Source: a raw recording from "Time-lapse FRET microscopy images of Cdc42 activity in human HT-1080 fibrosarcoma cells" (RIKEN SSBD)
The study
HT-1080 cells expressing Raichu-Cdc42 (11 recordings) or Raichu-Rac1 (8), one sensor per cell, were replated on collagen-coated glass for about 1 hour and filmed during spontaneous random migration. The collection was made to relate local GTPase activity to edge protrusion and retraction.

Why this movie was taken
It is one of the Raichu-Cdc42 recordings, not chosen for any event. The cell is in 10% serum; no drug or stimulus is recorded. Widefield, 60x oil. Left, grey: CFP + FRET emission, the amount of membrane-targeted sensor, not activity. Right, same field and time: FRET/CFP ratio, reporting Cdc42 activity, blue (1.56) through green and yellow to red (1.86); brightness follows sensor intensity and very dim areas are black. Each panel is 123 µm wide, 0.329 µm per pixel. There are 121 consecutive frames; the interval is uncertain (archive 10 min; about 1 min inferred as more likely), so use frame numbers. Background was subtracted and channels smoothed, without bleaching correction: slow whole-cell colour drift may be technical, fine speckle is noise, and ratios at dim edges or debris are unreliable.

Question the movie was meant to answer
How, if at all, does local Cdc42 activity relate to movements of the cell edge?

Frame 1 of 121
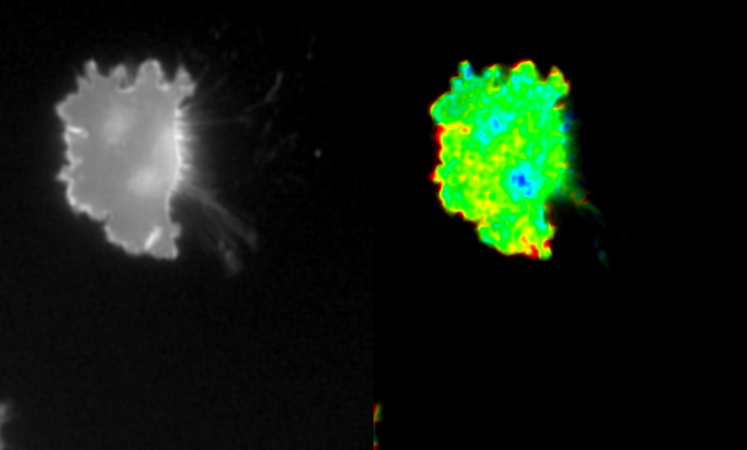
This is a single HT-1080 fibrosarcoma cell crawling on collagen, where actin polymerisation pushes the front out, adhesions grip the matrix and myosin contraction pulls the rear in. Cdc42 is a membrane-associated switch, loaded with GTP by GEFs and turned off by GAPs. In other cells, active Cdc42 drives actin assembly through N-WASP-Arp2/3 and formins, and sets polarity through PAK and Par6. Raichu-Cdc42 joins Cdc42 to a PAK-derived binding domain, so GTP loading folds the sensor and raises FRET, reporting the local GEF-GAP balance. The recording asks whether that balance changes with edge protrusion and retraction.

The cell is already spread and appears polarised. One long side is smooth and trails thin fibres still attached to the collagen, which suggests that this edge recently withdrew. The opposite margin is scalloped with sensor-rich folds, probably ruffles, and small lobes project from one end. Cdc42 activity is highest in a narrow, patchy rim along the scalloped margin and at the tip of the other end, and lower along the fibre-bearing side. It is lowest at two central, sensor-rich spots, perhaps internal membranes. The fibres are too dim for reliable ratios, and one frame cannot show which edges are advancing.

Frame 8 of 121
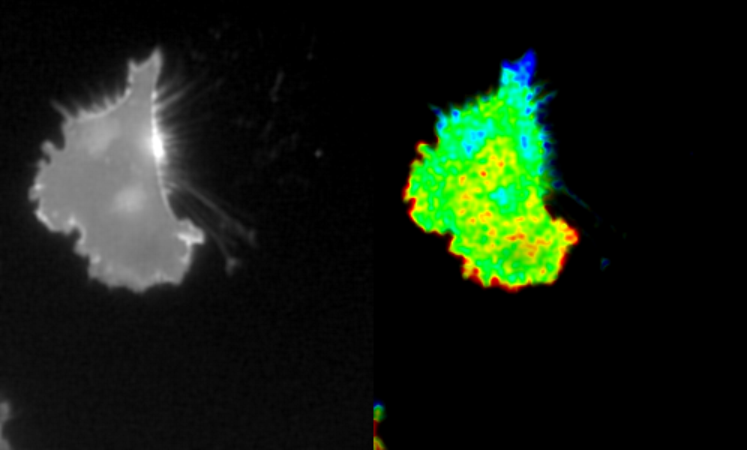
The cell is settling on one front and turning its opposite end into a tail. The lower end and the adjoining scalloped margin push out broad lobes, each gaining roughly 9-10 µm, and a new lobe swells from the lower corner of the fibre-bearing side. The lobed upper end withdraws, leaving new fibres on the collagen, while that long side bows inward, probably under myosin tension between adhesions.

Cdc42 activity follows this reorganisation: it stays high along the advancing margins, rises in and behind the new lobe, and falls across the upper end. One upper lobe is informative. It first extended with an active rim and kept that rim to frame 5 while its flanks withdrew. The rim dims at frame 6, and by 7-8, as the lobe itself thins, its tip becomes one of the least active regions. Here the loss of activity follows the collapse of the flanks and comes with the lobe's own thinning, so it may consolidate the tail rather than start it. Perhaps GEFs are now favoured at the winning front, though the ratio cannot separate that from more GAP activity in the tail.

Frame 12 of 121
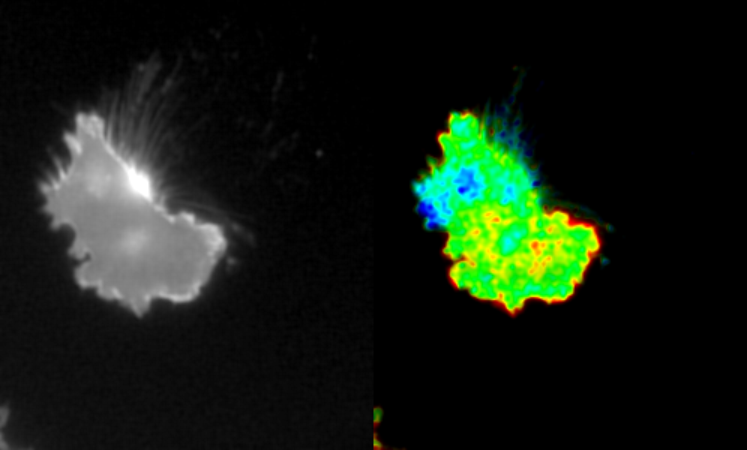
The cell has released its tail and is shifting its protrusive effort toward the side it once trailed. Between frames 8 and 9 the upper end snaps back more than 20 µm, leaving long fibres, a speed that suggests adhesions failing under stored myosin tension. Its tip had already lost Cdc42 activity over the two or three frames before, as it thinned. The recoiled side then carries a dense patch of sensor without high Cdc42 activity, probably folded membrane.

Beside the recoil, a small lobe pushes out by frame 10. Its Cdc42 activity is high from frame 9 to 11, then fades behind the rim at 12 as growth stalls, perhaps a brief response to lost tension. The lower lobe advances about 7 µm toward the old fibres with a persistently active rim.

The scalloped flank's upper lobe does the reverse: its interior activity falls at frames 9-10, while its outline barely moves, and only then does it withdraw into spikes. Here the loss of activity precedes most of the retraction, a clearer order than at the released tip, where loss and thinning came together.

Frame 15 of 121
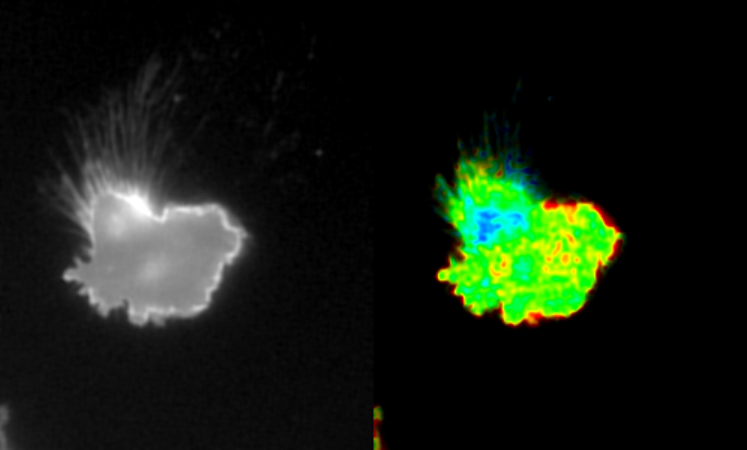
The cell is now collapsing its old upper end into a broad rear while its opposite side leads. The scalloped flank's upper lobe, already low in Cdc42 activity, withdraws first. The upper tip still has an active rim at frame 12. Its activity drops sharply at frame 13 with only slight narrowing, and then it pulls back about 25 µm by frame 15, leaving a fan of fibres. So activity loss precedes most of the retraction a second time, perhaps because weaker actin assembly lets myosin tension win, although failing adhesions could cause both. The higher ratios among the fresh fibres are too dim to count as reactivation.

A low-activity, sensor-rich spot travels with the recoiling body, which fits internal membrane carried along rather than a signal at the edge.

Opposite, the lobe advances about 7 µm over the old fibres and broadens, its rim staying active throughout. Here high activity accompanies sustained protrusion, but does not show which comes first.

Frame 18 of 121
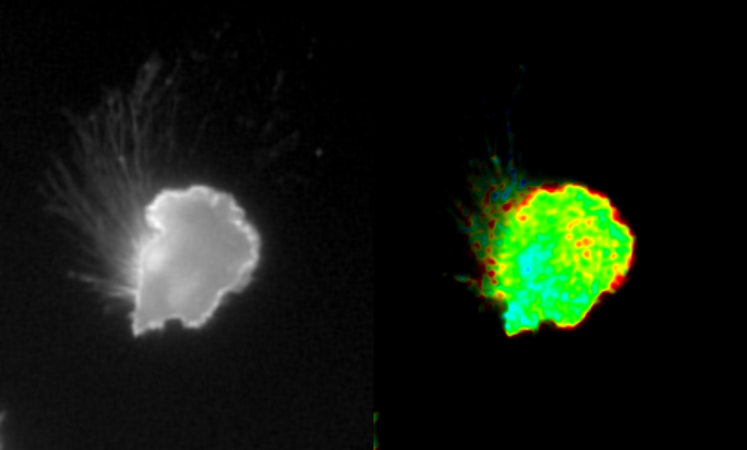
The cell is dismantling the last lobe of its old scalloped flank, leaving a compact body with a broad active front. The rear recoils further into its fibres by frame 16. The flank lobe's tip stays anchored through frame 17, but Cdc42 activity drops across the lobe at 16, and by 17 the tip is low and the lobe has thinned. Only then, by frame 18, does it pull back roughly 23 µm, leaving thin fibres.

This is the third case where activity loss precedes most of a retraction. It fits a weakened protrusive lobe held by adhesions until they fail under tension, though tension or thinning could itself lower activity. The neighbouring lower corner has now also dimmed in activity while still extended.

The opposite margin advances about 5-6 µm. Its upper end spreads back toward the recoil fibres with an active rim, so Cdc42 stays concentrated where the cell gains ground. The low-activity central spot again moves with the body.

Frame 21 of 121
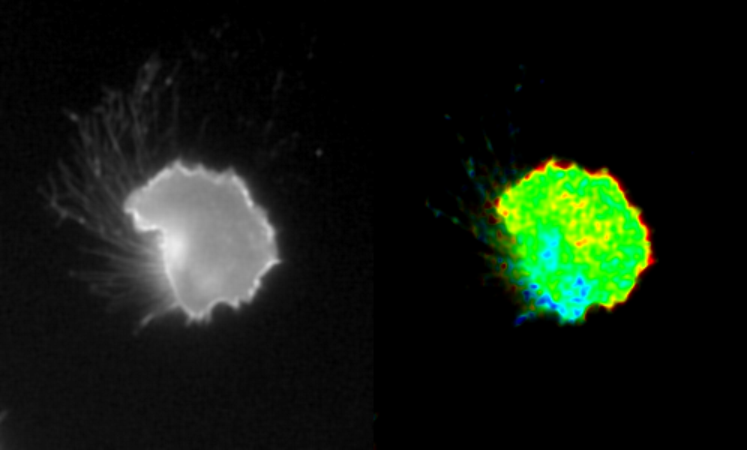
The cell has released its last anchored rear corner and is now turning its front back toward the ground it abandoned. The corner was already low in Cdc42 activity at frame 18. Its activity falls further through frames 19-20 while the tip stays put and the corner narrows, and by 21 it has pulled in roughly 15 µm, leaving a short fibre. This is a fourth case with activity loss ahead of most of the withdrawal, although the later fall accompanies narrowing, so tension or thinning could contribute.

The neighbouring lower margin offers a test: its active rim largely disappears at frame 19 and low activity spreads behind it, yet it has moved inward only slightly.

The opposite half keeps an active rim as its upper end advances about 8 µm and hooks over the recoil fibres. Perhaps GEF input persists there while GAPs dominate the rear. Because that rim was active before this advance, Cdc42 may help sustain the turn, but the frames do not show that it starts it.

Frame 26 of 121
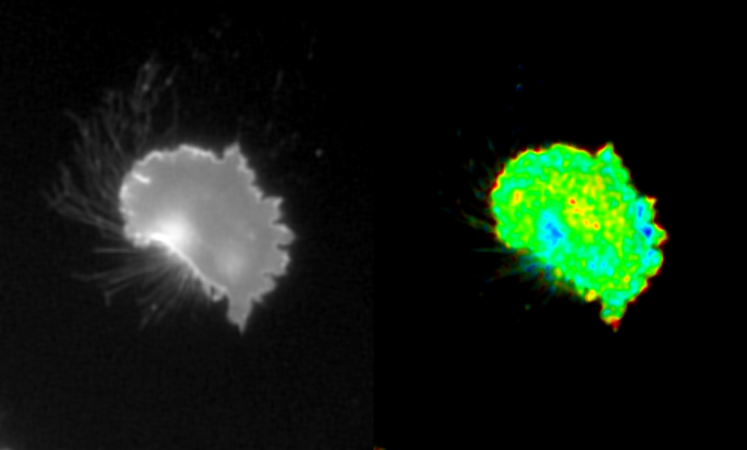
The cell is turning into the ground it abandoned, and its former lower margin has become the rear. That margin had already lost its active rim by frame 19, and at frame 22 it snaps in roughly 7 µm, leaving a brush of fibres. This is a fifth case of Cdc42 activity falling first, now with a clear delay.

The hook over the old fibres becomes more active at frame 22, then fills out into a broad lobe. Its interior activity later declines while a thin active rim remains, and an internal sensor-rich streak at frames 25-26 is probably a ruffle folding back.

The margin opposite this lobe argues against activity simply setting edge movement. From frame 23 activity falls behind its rim, more than elsewhere in the cell, and the rim itself weakens, yet its points still advance about 4 µm as it becomes jagged. Nearby, a narrow projection lengthens about 5 µm from a low-activity corner, with high tip ratios appearing only at frames 25-26. Existing actin or Rac could perhaps sustain this growth.

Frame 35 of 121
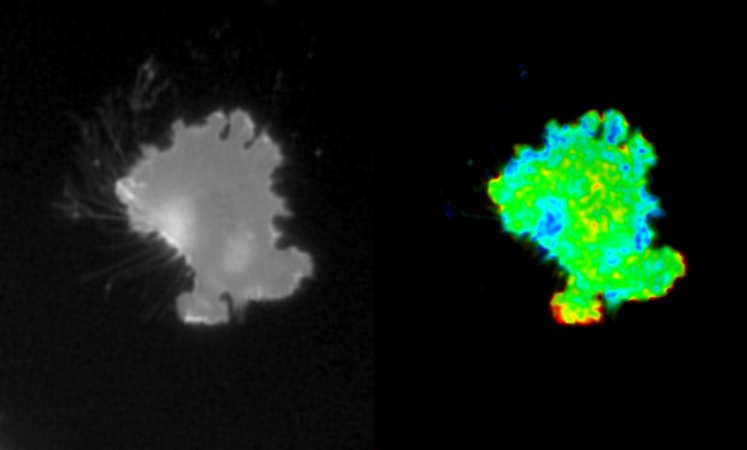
The cell is giving up its turn and starting two new fronts at its lower end. Cdc42 activity is already raised at the rear margin's lower corner from about frame 28, and is strong at 31, when only a slight bulge shows. By 35 a lobe has pushed out about 6 µm, spread to roughly 17 µm wide and become the most active region. It is sensor-rich, so this is not a dim-edge error. Activity appearing this early fits local GEF input starting Arp2/3-driven growth. A second lobe, beside the jagged margin, gains an active rim by frame 32 and grows mostly after 33, with only moderate activity inside; here activity rises with growth rather than clearly before it.

Between them, the narrow projection loses its active tip, is low by frame 32 and has shortened by 35. The jagged margin, low inside since frame 23, withdraws its spikes about 4 µm only now.

The upper margin is a partial exception. Activity behind its rim is low from about frame 27, yet it advances about 11 µm while splitting into lobes. The rim itself stays active to about 30, when most of this ground has been won, and has faded by 33 as the advance slows. Low interior activity may therefore mark a front losing cohesion, while the thin rim tracks its movement better.

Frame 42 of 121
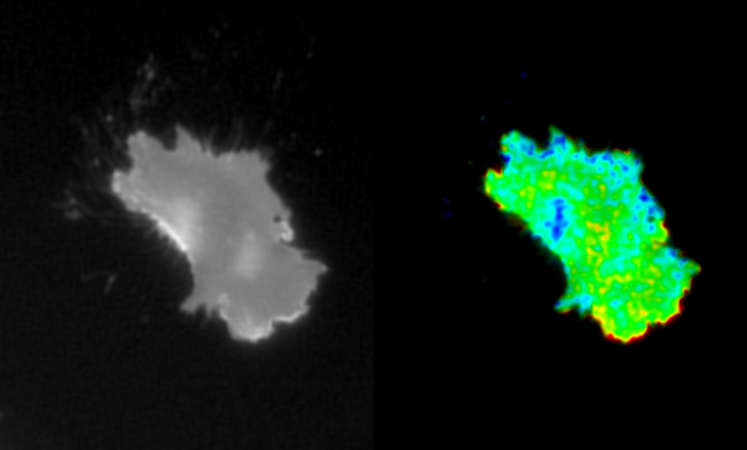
The cell's two competing fronts resolve, and the more active one loses. The rear-corner lobe was the most active region at frame 35 and still spreads slightly to 37. Its Cdc42 activity weakens behind the rim first, the rim stays high through 38, and at 39 both drop sharply, just as the lobe starts to draw back to points. Most of its withdrawal, about 10 µm, follows by 41-42. So a burst of activity may start a lobe without securing it, and here the loss comes with the first sign of retraction.

The lobe beside the jagged margin keeps an active rim, and from frame 37 its lower side advances roughly 10-13 µm, filling the gap between the lobes. Perhaps new adhesions and GEF input favour this broader front, or the fronts compete for shared Rac or actin.

The split upper margin, already low, falls further at 36-37 while its lobes remain out, then pulls back by 39, supporting the idea of a front losing cohesion. Beside it, a lobe with an active rim pushes into the old fibres; its activity drops by 41-42, but it has not yet clearly withdrawn.

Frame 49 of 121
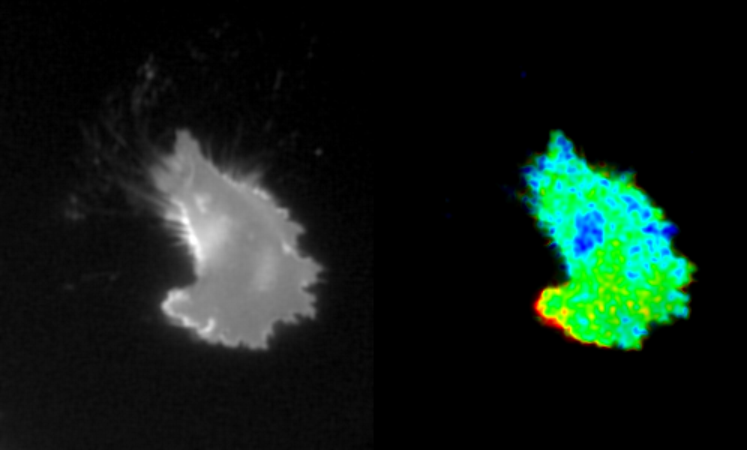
The cell is rebuilding a front at the lower corner it had just given up, so the contest between fronts that seemed resolved at frame 42 was not. The corner's low-activity points gain an active rim at frame 43 while the notch beside them starts to fill. The rim persists, but most outward growth, about 6 µm, comes between frames 45 and 49, as a rounded lobe with sensor-rich folds, probably ruffles. Activity leads this extension but accompanies the first broadening, perhaps because renewed GEF input restarts actin assembly on remaining adhesions.

The previously winning margin loses its rim from about frame 45, first along its outer side, and turns jagged with little net movement, so activity loss accompanies stalling here. The lobe in the old fibres is low by 44, but mostly withdraws at 48-49, about 14 µm in all, again with a delay. Two sites flare only briefly. The neighbouring upper tip brightens at 43-44 and gains 2-3 µm that it loses again by 45. The flank above the stalled margin swells about 4 µm behind an active rim at 43-46, then fades by 48-49. Active Cdc42 can thus accompany short protrusions without lasting ones.

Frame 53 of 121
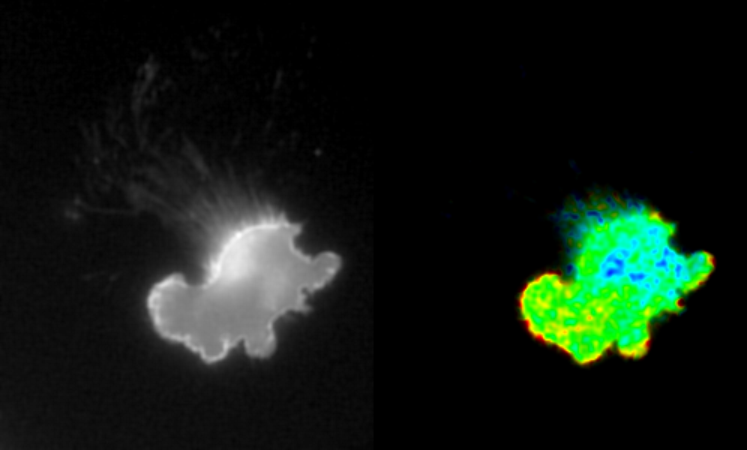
The cell releases its upper end as a tail and consolidates the rebuilt lower corner as its main front. The upper end has been low in Cdc42 activity since about frame 46, after its brief flare at 43-44. It thins and splays into fibres through 51-52, its tip dimming further at 52, then recoils roughly 30 µm in a single frame interval, probably as adhesions fail under myosin tension. Low activity clearly comes first, but the wait of several frames suggests that adhesion failure, not Cdc42 loss, sets the moment of release.

The lower corner swells about 5 µm into a broad lobe, with activity high both at its rim and behind it, and this began before the recoil. The stalled, jagged margin also restarts in places. One point gains an active rim at frame 50, with little displacement, then extends about 6 µm by 53. Another reactivates at 52 and rounds into a lobe at 53. Activity slightly leads both, which fits local GEF input restarting actin growth, while the notches between them stay put or withdraw.

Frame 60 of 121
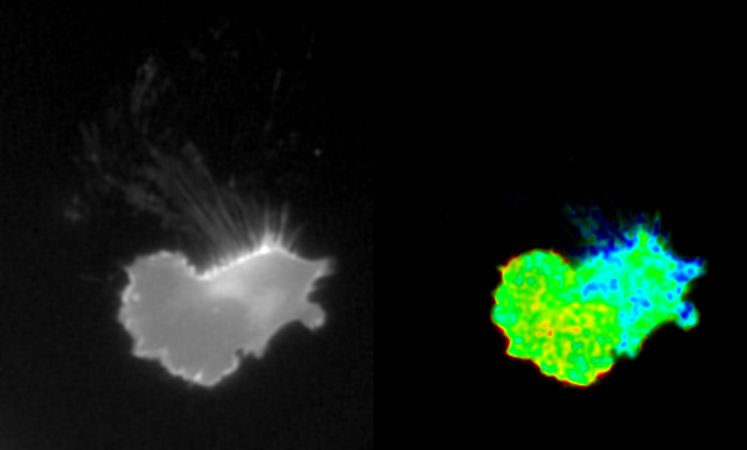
The cell is now committing to one front: the lower corner spreads about 8-9 µm in several directions, with Cdc42 active both at its rim and well behind it, while the other half becomes a low-activity rear. Because the interior and rim were already active at frame 53, this fits sustained expansion rather than a fresh trigger.

The restarted points do not last. The longest loses activity by frame 55, still extended, narrows to a point and shortens only about 4-5 µm by 60; its lower neighbour also dims but barely moves. A third extends roughly 7 µm with an active edge, then is low by 60, not yet withdrawn.

Beside the recoiled edge, a corner pushes out about 5 µm behind a very active rim at 54-55, fades by 58-59, then pulls in about 10 µm at 60. This resembles the short burst after the first recoil, perhaps again triggered by lost tension. The main front may outcompete these sites for GEFs or actin, though internal membrane could lower ratios in the sensor-rich rear.

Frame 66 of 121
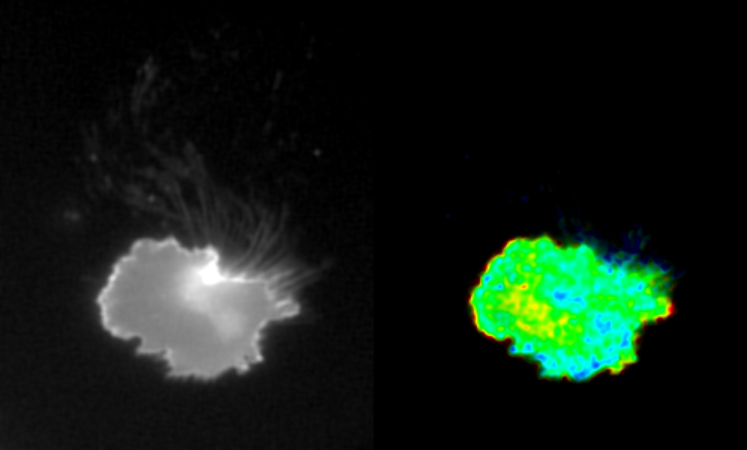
The cell is narrowing its front as the rear collapses. The outer and upper sides advance about 8 and 5 µm with a persistently active rim, but the lower side, which was active at frame 60, loses activity in patches from frame 61. It becomes low and jagged by 65-66 while pulling back only a few microns. The broad commitment I described at frame 60 therefore did not hold, and Cdc42 loss here again accompanies stalling more than retraction.

The rear lobe that was already least active at 60 stays out through 61, narrows, then withdraws roughly 10 µm by 63. The low upper corner follows later, leaving fibres, which fits weak protrusion held until adhesions fail. Sensor-rich, probably folded membrane gathers at the recoiled edge without high Cdc42 activity.

After this release, small active sites appear on the rear flank. One bulges only about 2 µm at 64-65 as its rim becomes active; another has an active tip at 66 but stands out mostly because its neighbours withdraw. Activity here may resist retraction, perhaps through tension-linked GEF input.

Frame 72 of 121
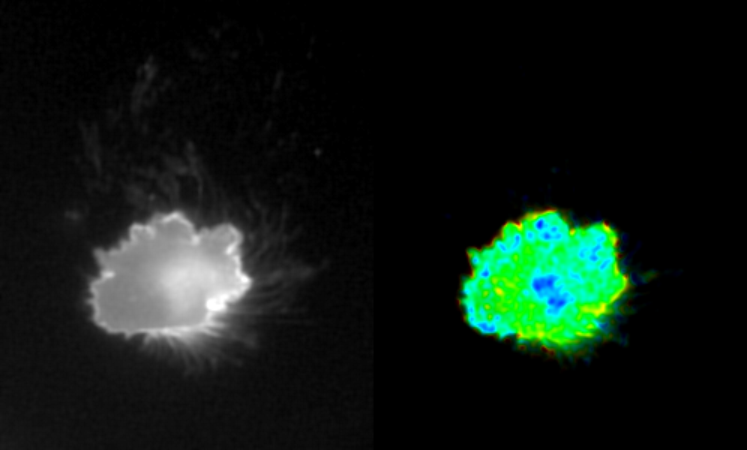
The cell is pulling in its old lower half and turning upward into its abandoned fibres. The lower margin, already low in Cdc42 activity, withdraws about 12-14 µm and becomes a smooth, fibre-bearing rear. Its rear corner holds on, briefly regaining an active tip at frames 69-70; that tip is low by 71 and gone by 72, so a short burst does not rescue it. The active rear projection seen at 66 is low by 67, thins and retracts by 72, weakening my suggestion that activity resists retraction.

The upper margin advances about 8 µm as two lobes. One grows from the folded, recoiled edge with an active rim by 68, perhaps using stored membrane. Both have low interiors by 72. The outer front still gains about 4 µm to frame 69, then loses much of its active rim by 70 and stalls, jagged.

Activity also rises near the lower rear after withdrawal, so high Cdc42 need not mean protrusion. The central low spot enlarges, probably from internal membrane in the thicker body.

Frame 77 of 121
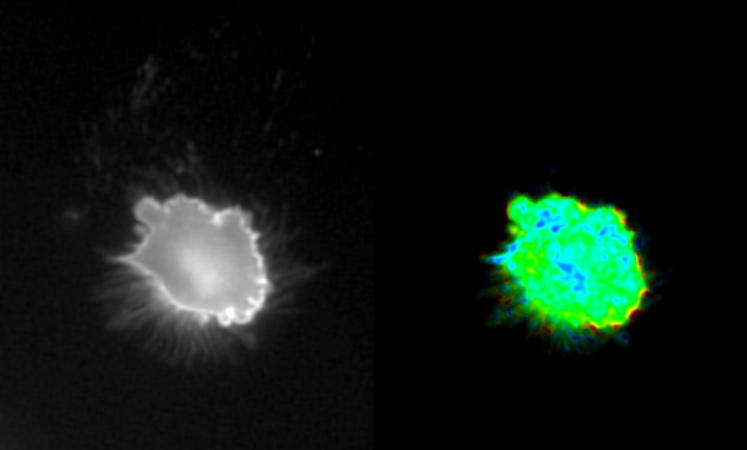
The cell is reversing its polarity: its former outer front collapses into a rear, while the previously recoiled side becomes a front. The outer-lower corner was already low in Cdc42 activity at frame 72 and falls further at 74-75 while still extended. The margin beside it bows inward, the corner thins at 76, and by 77 it has pulled in roughly 15 µm, leaving a fan of fibres. Again activity falls before most of the retraction, with adhesions probably setting the release. A low-activity spike above it still holds.

Opposite, the lower rear that became active by frame 72 keeps a strong rim from 73 onward and advances gradually, about 7 µm, as its sensor-rich folds spread into a ruffled lobe. I took that activity as a sign that high Cdc42 need not mean protrusion; it now looks more like an early step in front building, perhaps through local GEF input.

The upper lobes still gain about 6 µm with thin active rims and low interiors, so rim activity tracks protrusion better here.

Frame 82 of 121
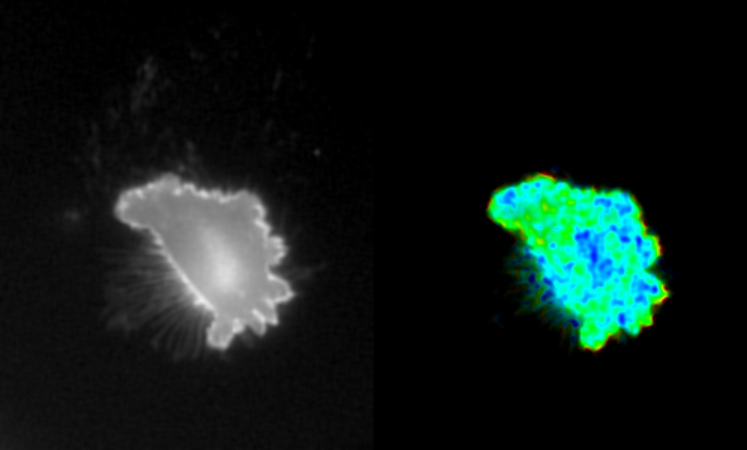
The cell settles its reversed polarity, pulling its old front into a taut, smooth rear while lobes spread from both ends of that rear and from the opposite side, now the outer margin. The low-activity spike releases by frame 78, leaving fibres. The margin below it then draws in about 8 µm and straightens, probably under myosin tension. Here the usual order fails: behind this margin Cdc42 activity stays moderate through 79, declines near its lower end from 80, and by 82 is low along that lower half, while the upper half stays near the cell's average. Loss thus accompanies or follows withdrawal and may consolidate the rear.

The lower lobe is most active at 78-79 as it emerges, then extends about 8 µm in all while activity declines, which fits an early burst of GEF input. The upper lobe gains about 6-7 µm with an active rim and merges with its neighbour. The outer margin also advances, about 8 µm, but splits into lobes with active tips and low interiors, perhaps losing cohesion. The cell-wide drop at 82 makes relative differences safer to read than absolute ratios.

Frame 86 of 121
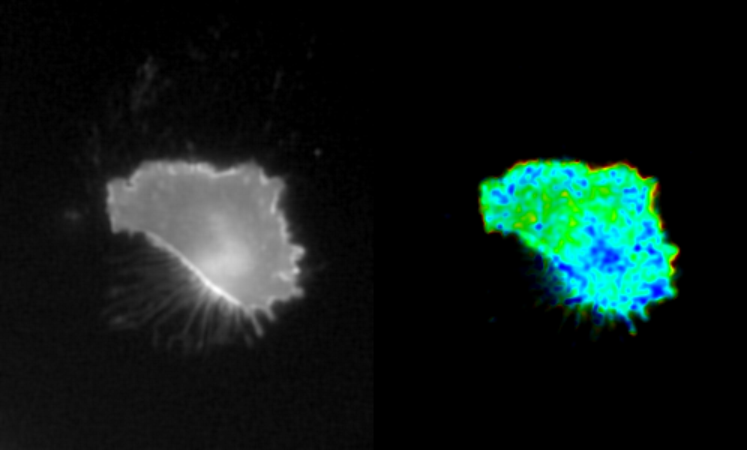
The cell is dropping the lower lobe and joining its upper lobes into one broader front above the taut rear. The lower lobe's rim is still active at frame 83. Cdc42 activity then falls across the lobe at 84 while it remains extended, and by 85 it has narrowed to a very low point; by 86 it has withdrawn about 14 µm, leaving fibres. Again an early burst did not secure a lobe, and the loss preceded most of the retraction. Adhesions probably held the tip briefly against myosin tension.

The upper-outer corner shows activity and advance rising together. It was already moving outward behind a moderately active rim, dips with the whole cell at 82, then brightens steadily from 83 to 86 as it advances about another 8 µm. This fits GEF input and actin assembly reinforcing a front already under way rather than a fresh trigger. The neighbouring upper margin advances too, while its interior stays low in patches. The lower outer corner is now low but still extended, so it is a candidate for later withdrawal.

